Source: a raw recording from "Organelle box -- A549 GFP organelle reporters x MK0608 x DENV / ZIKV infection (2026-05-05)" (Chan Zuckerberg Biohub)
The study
Live human lung adenocarcinoma A549 cells carry one GFP organelle marker and one mCherry virus reporter. Wells receive MK-0608, an inhibitor of viral genome replication, or its solvent DMSO, with or without dengue or Zika virus.

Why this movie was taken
It is one of 16 fields of well D3, uninfected and given 30 µM MK-0608, a drug-only control; uninfected DMSO fields (well D2) are the vehicle comparison. Top left: GFP-G3BP1, a stress granule marker (maximum projection, possibly not the cells' whole depth). Top right: label-free phase, one plane. Bottom left: mCherry pAL40, a DENV infection sensor; from general knowledge, such sensors are anchored in the endoplasmic reticulum and move into the nucleus when cut by viral protease. Bottom right: merge, GFP green, mCherry magenta. Four frames, at 0, 6, 12 and 18 h after the first; the time of drug addition is not given. 0.353 µm per pixel. Spinning-disk confocal; fluorescence is reduced in size, gamma 0.7, can saturate, and has no bleaching, drift or focus correction. Cells can move, divide or detach unseen between frames; fields of one well may overlap and are not independent replicates.

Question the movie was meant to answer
Without virus but with the drug, how do the cells, the G3BP1 signal and the sensor signal look over 18 h, and does anything change?

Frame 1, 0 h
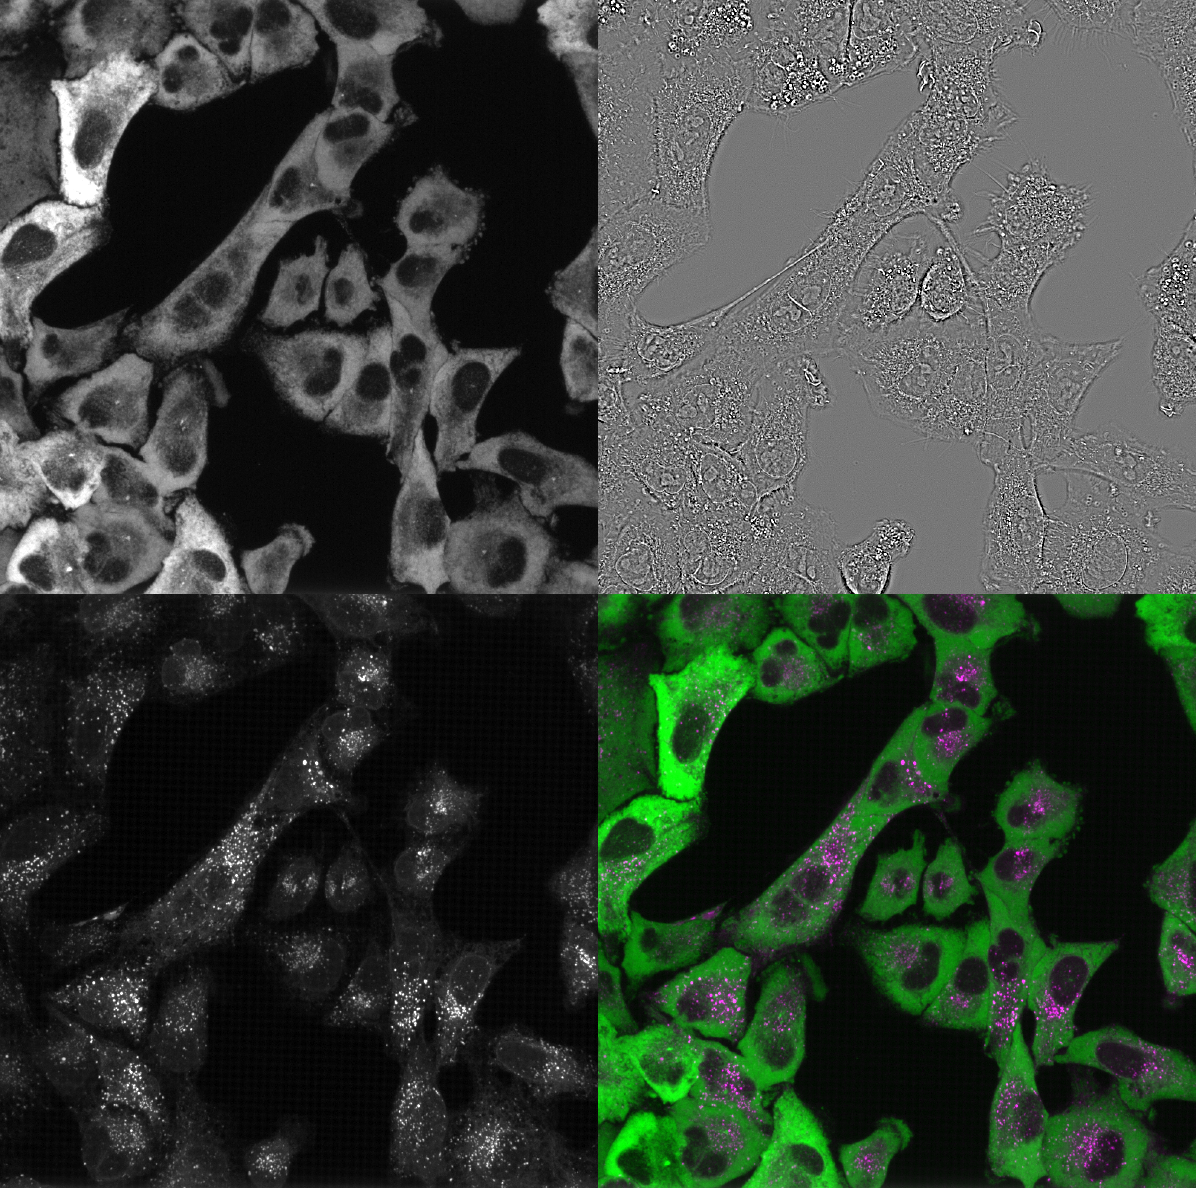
These A549 cells, lung epithelial tumour cells, are at rest with respect to both reporters. G3BP1 is an RNA-binding protein. It is normally dispersed in the cytoplasm, but when translation initiation stalls and free mRNA accumulates, it condenses with that mRNA into stress granules. Here GFP-G3BP1 fills the cytoplasm smoothly and leaves the nuclei dark. Roughly a quarter of the cells hold one or two bright specks, usually near the nucleus, far short of the many granules of an acute stress response, and expression differs strongly between neighbours.

The sensor should stay on the ER until a viral protease frees its mCherry to enter the nucleus. With no virus present, nuclei show no clear filling. Most mCherry sits in puncta clustered beside the nucleus, over a faint cytoplasmic haze; the puncta are probably reporter turned over into lysosomes, where red fluorescent proteins of this kind resist degradation (PMC9385206).

The cells are spread and subconfluent, with fine fibres at free edges. Two small paired cells with compact nuclei look like recent daughters, though no division was seen. Several nuclei are already lobed, and one sensor-rich cell in the strip between the upper gaps seems to hold two nuclei pressed together.

MK-0608 is a nucleoside analogue whose triphosphate stops viral RNA polymerase (PMC4862633). Without that target, the test is whether the drug itself stresses cells, slows growth or disturbs the sensor. Its exposure time is unknown, so this is not necessarily an untreated baseline.

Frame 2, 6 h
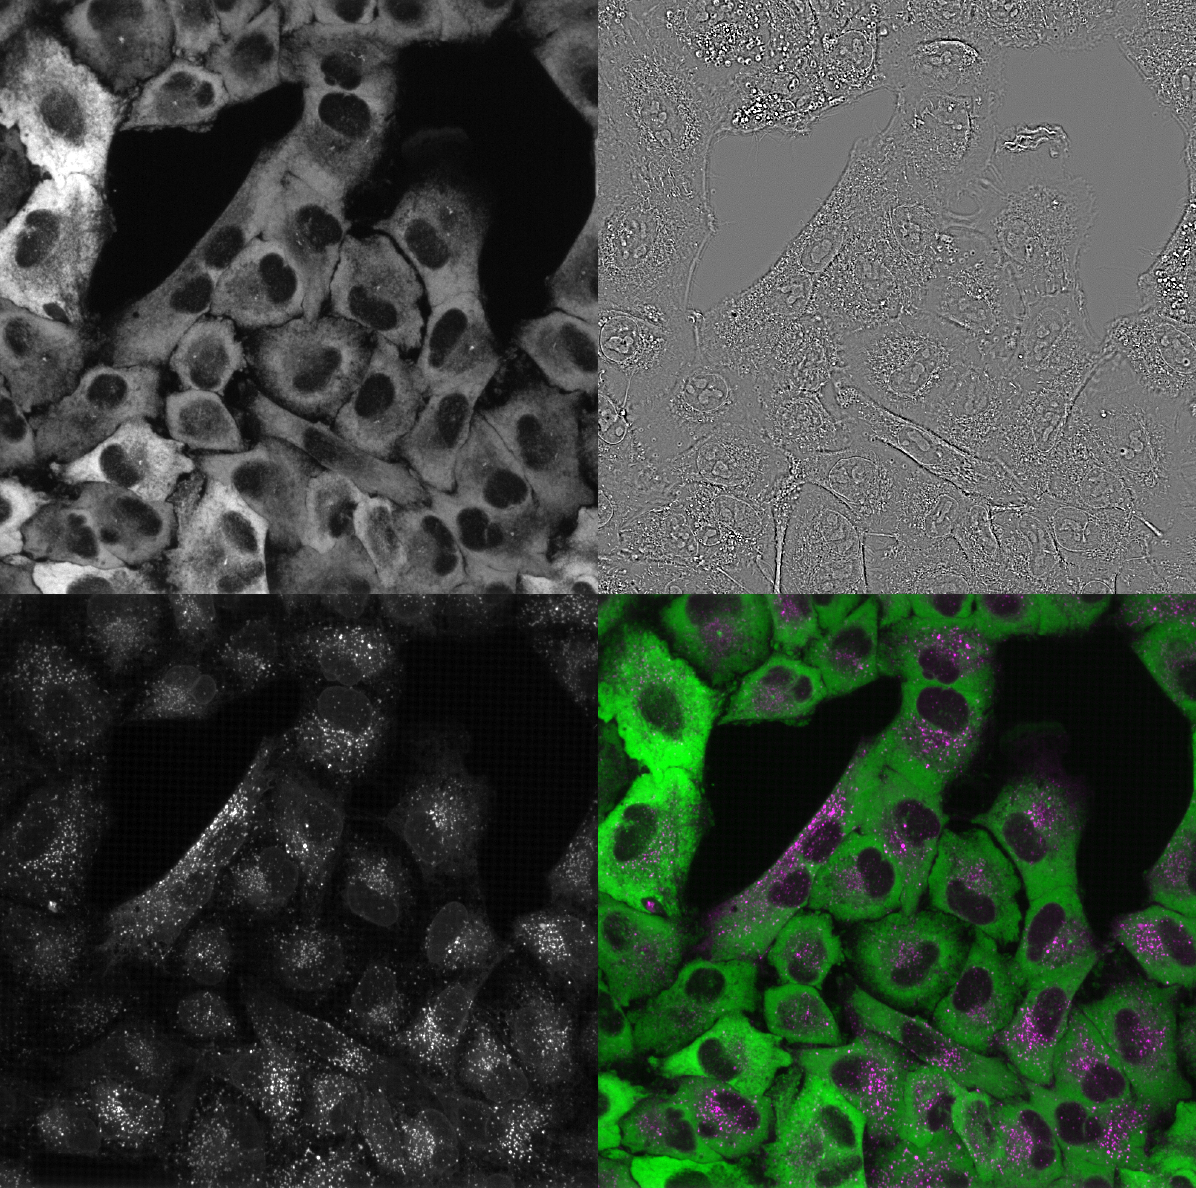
The cells are closing their open space by spreading, crawling and probably dividing, so the drug has not stopped them moving or spreading. The gap in the lower middle is now packed with cells, and more nuclei lie in view, though immigration could add to these as well as division. The two small paired cells have probably become the two broad, flattened cells in about the same place, as daughters do when they re-spread. Another small adjacent pair lies nearby, but no mitosis was caught. Two upper gaps remain, both narrower. At the larger one a cell extends a thin, faint lamella with a ruffle in phase, where spiky edges stood before. Cells now cover about nine tenths of the field, against about three quarters at 0 h.

G3BP1 remains dispersed, with only isolated specks, so translation shows no sign of the broad stall that assembles stress granules, although a brief episode between frames would be missed. The sensor keeps its perinuclear puncta, and faint rims around some nuclei fit ER-anchored protein in the continuous nuclear envelope. No nucleus clearly fills with mCherry, as expected without viral protease.

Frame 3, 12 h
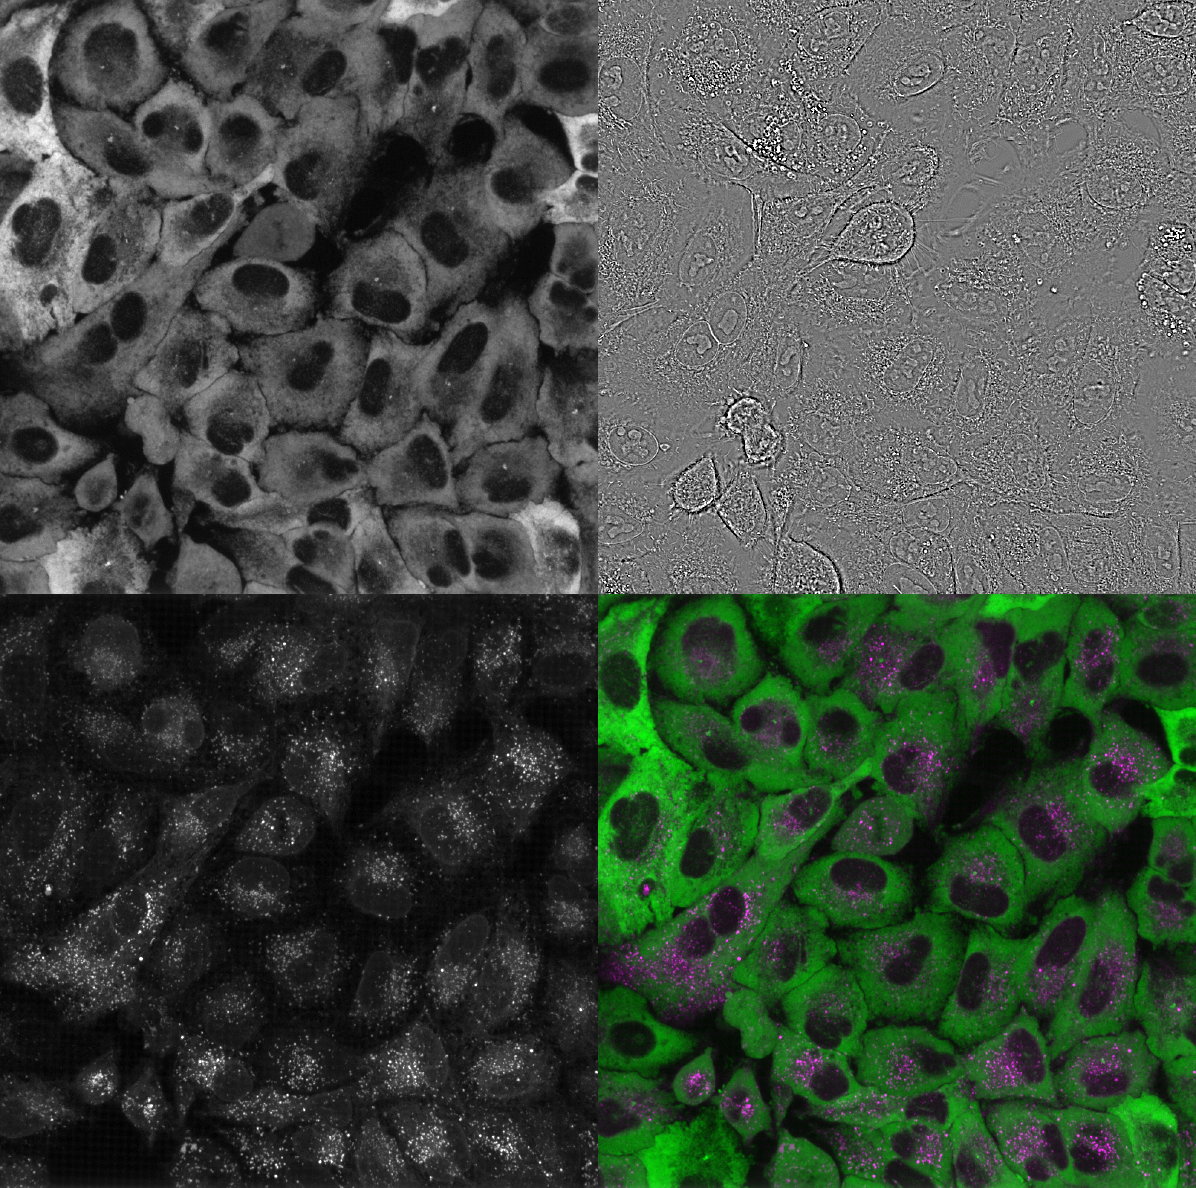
The cells have nearly closed the two large upper gaps by spreading and crawling, probably helped by division, leaving only small openings between them. Better evidence that they still cycle under MK-0608 is a rounded cell near the centre, held by retraction fibres. GFP-G3BP1 fills it without a dark nucleus, as happens when the nuclear envelope breaks down in mitosis. A narrow band about 10 µm long across its middle excludes both G3BP1 and the sensor. This fits a metaphase plate seen edge-on, with chromosomes keeping cytoplasm and membranes out, though they are unlabelled. A second rounded cell filled with G3BP1 is cut by the lower edge and cannot be staged.

At lower left, two small neighbouring cells resemble recent daughters. The high-contrast cell beside them is pinched at the waist into two lobes, each filled with G3BP1, so it is probably in cytokinesis. Small blebs at one end leave early death possible, and one frame cannot exclude it.

G3BP1 stays dispersed with isolated specks, even in the rounded cells, so there is still no sign of a general stress-granule response. The sensor keeps its perinuclear puncta and faint nuclear rims. The haze over a typical nucleus stays slightly weaker than the cytoplasm around it, at about 0.8 of its level as at 0 and 6 h, so nothing suggests that the drug causes false sensor activation.

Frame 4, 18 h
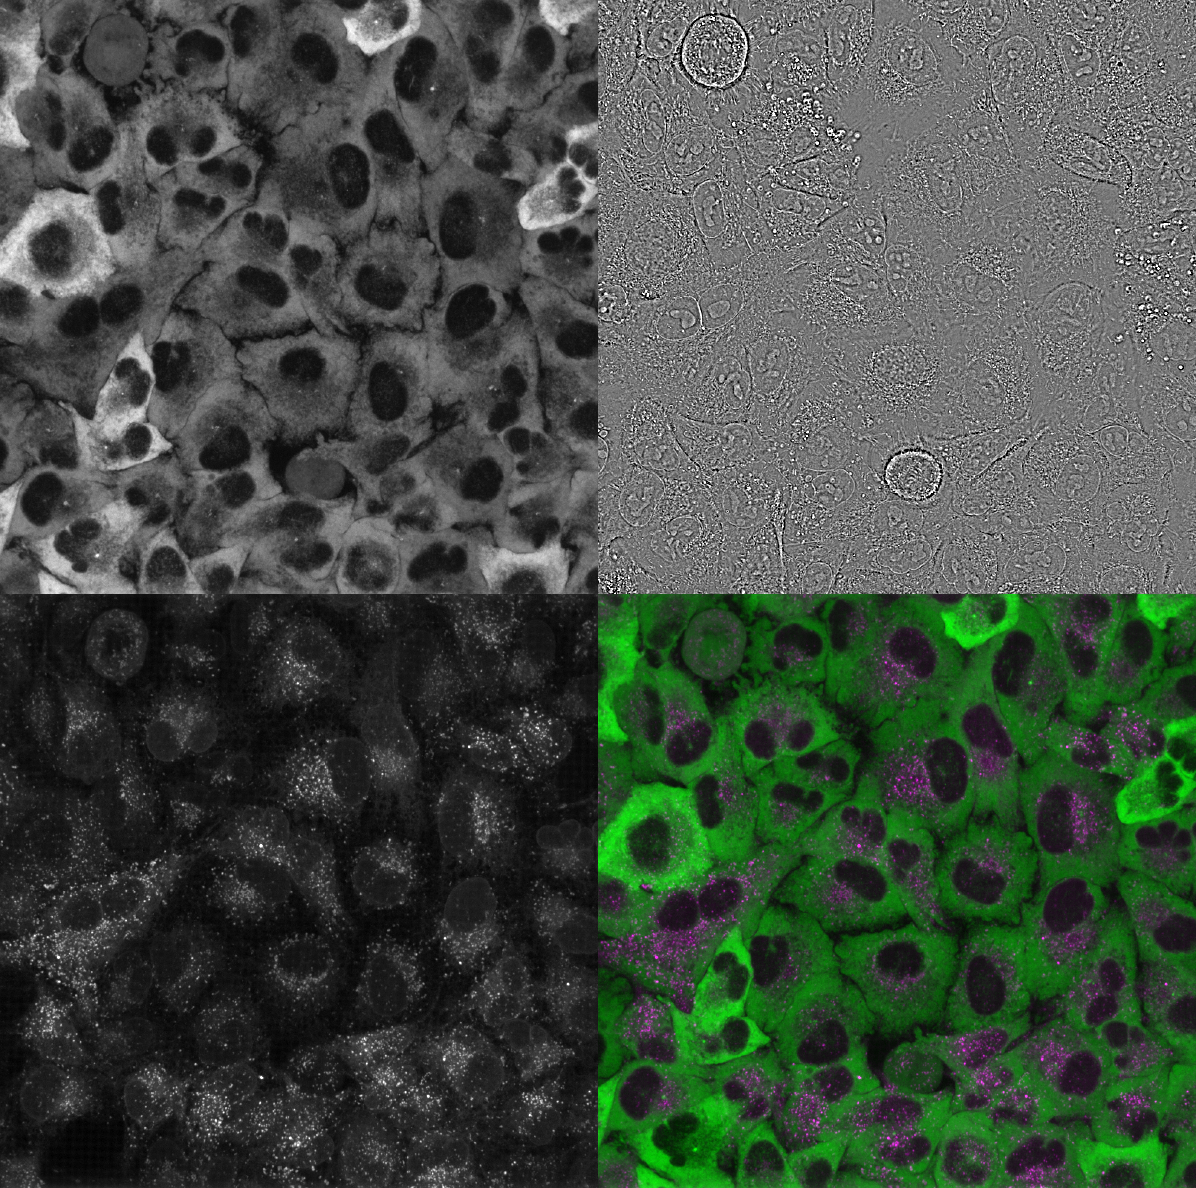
The cells have reached near-confluence under MK-0608, and they still appear to enter mitosis. The large upper openings are now covered, with narrow seams between most neighbours. Two new smooth, round cells have GFP-G3BP1 throughout and no dark nucleus. In the upper one the sensor forms a ring around a darker centre, as expected if mitotic ER is pushed out of the zone held by spindle and chromosomes (PMC9066052). The rounded cell of 12 h is gone, and two small neighbours with lobed nuclei near its place are probably its daughters. The pinched lower-left cell is gone too. Two small adjoining cells lie at its place, rich in G3BP1 and, like it, poor in sensor puncta. They may be its daughters, which would favour division over death, but six hours without a frame leave the match tentative.

Several nuclei look lobed or paired, as some did at 0 h. Untreated-vehicle (DMSO) fields show the same shapes, including in their first frame, so these nuclei are no sign of a drug effect by themselves. Recent mitotic exit or the unstable genome of a tumour line are enough to explain them.

G3BP1 remains dispersed with isolated specks, and sensor puncta stay perinuclear with only weak nuclear haze. Over the sampled 18 h, this field therefore shows a denser, probably dividing layer without visible stress-granule induction or clear sensor activation, though brief responses or slower cycling could be missed.

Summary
G3BP1 is normally dispersed in the cytoplasm and condenses with untranslated mRNA into stress granules when translation initiation stalls. The sensor should keep mCherry on the ER until viral protease frees it to enter nuclei. MK-0608 targets viral genome replication, so uninfected A549 cells should mainly reveal off-target effects.

At 0 h the cells covered about three quarters of the field, with G3BP1 dispersed and sensor puncta beside nuclei, probably in lysosomes. By 6 h cells had filled the lower gap and were spreading into the upper ones. By 12 h only small openings remained. One rounded cell held a plate-like band free of both reporters, probably a metaphase plate, and a two-lobed cell was probably in cytokinesis. By 18 h the layer was nearly confluent, with two more round, probably mitotic cells. Spreading, migration and probably division together closed the space. At every time point G3BP1 stayed dispersed apart from isolated specks, and no interphase nucleus clearly filled with mCherry.

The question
Without virus but with MK-0608, the cells spread, became more crowded and probably divided (0 to 18 h, with probable mitoses at 12 and 18 h). G3BP1 formed no field-wide stress granules, and the sensor was not clearly activated in any of the four frames. The typical nucleus stayed at about 0.8 to 0.9 of the surrounding sensor haze throughout.

Three DMSO fields look much the same. They close their gaps, show rounded cells and lobed nuclei, and keep G3BP1 dispersed and nuclei unfilled. Approximate nuclear counts rose 1.4- to 1.6-fold in the two drug fields that began sparse and 1.4- to 1.7-fold in the DMSO fields. No gross drug effect is therefore apparent.

The movie answers partly. One well per treatment cannot exclude a modest slowing of growth. Brief granule responses could fall between frames, dosing time is unknown, and fields of one well are not replicates. There is also no positive control showing that either reporter can respond.

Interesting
1. Lobed or closely paired nuclei are conspicuous at 18 h, but they are present at 0 h and in DMSO fields from their first frame. Normal A549 variation, recent mitotic exit or faulty segregation could explain them. I am confident of the shapes and that the drug is not needed for them, but not of any difference in frequency. Blind counts with a DNA dye in D3 and D2, plus imaging every few minutes, would test this.

2. A sensor-rich cell in the strip between the two former upper gaps seems to keep two nuclei from 0 to 18 h, pressed together with a bright line between them in phase at 0, 12 and 18 h. One nucleus keeps an irregular nucleolus and the other a rounder one, which supports following the same pair. It is probably a stable binucleate cell, perhaps from an earlier failed cytokinesis, since it was so from the first frame; two overlapping cells remain possible. My confidence is moderate. A membrane label and continuous tracking would decide.

3. The brightest sensor puncta lose about 40% of their contrast by 18 h, while puncta become more numerous and the median signal over cells rises. The puncta also dim in DMSO fields (about 24 to 31%, against 27 to 54% in the drug fields), so the drug is not needed. Division could split a lysosomal store while fresh reporter keeps being made, but bleaching, focus and haze from a denser layer could contribute, so confidence in a biological change is low. Raw intensities per cell, a lysosome dye and less frequent exposure would separate these.

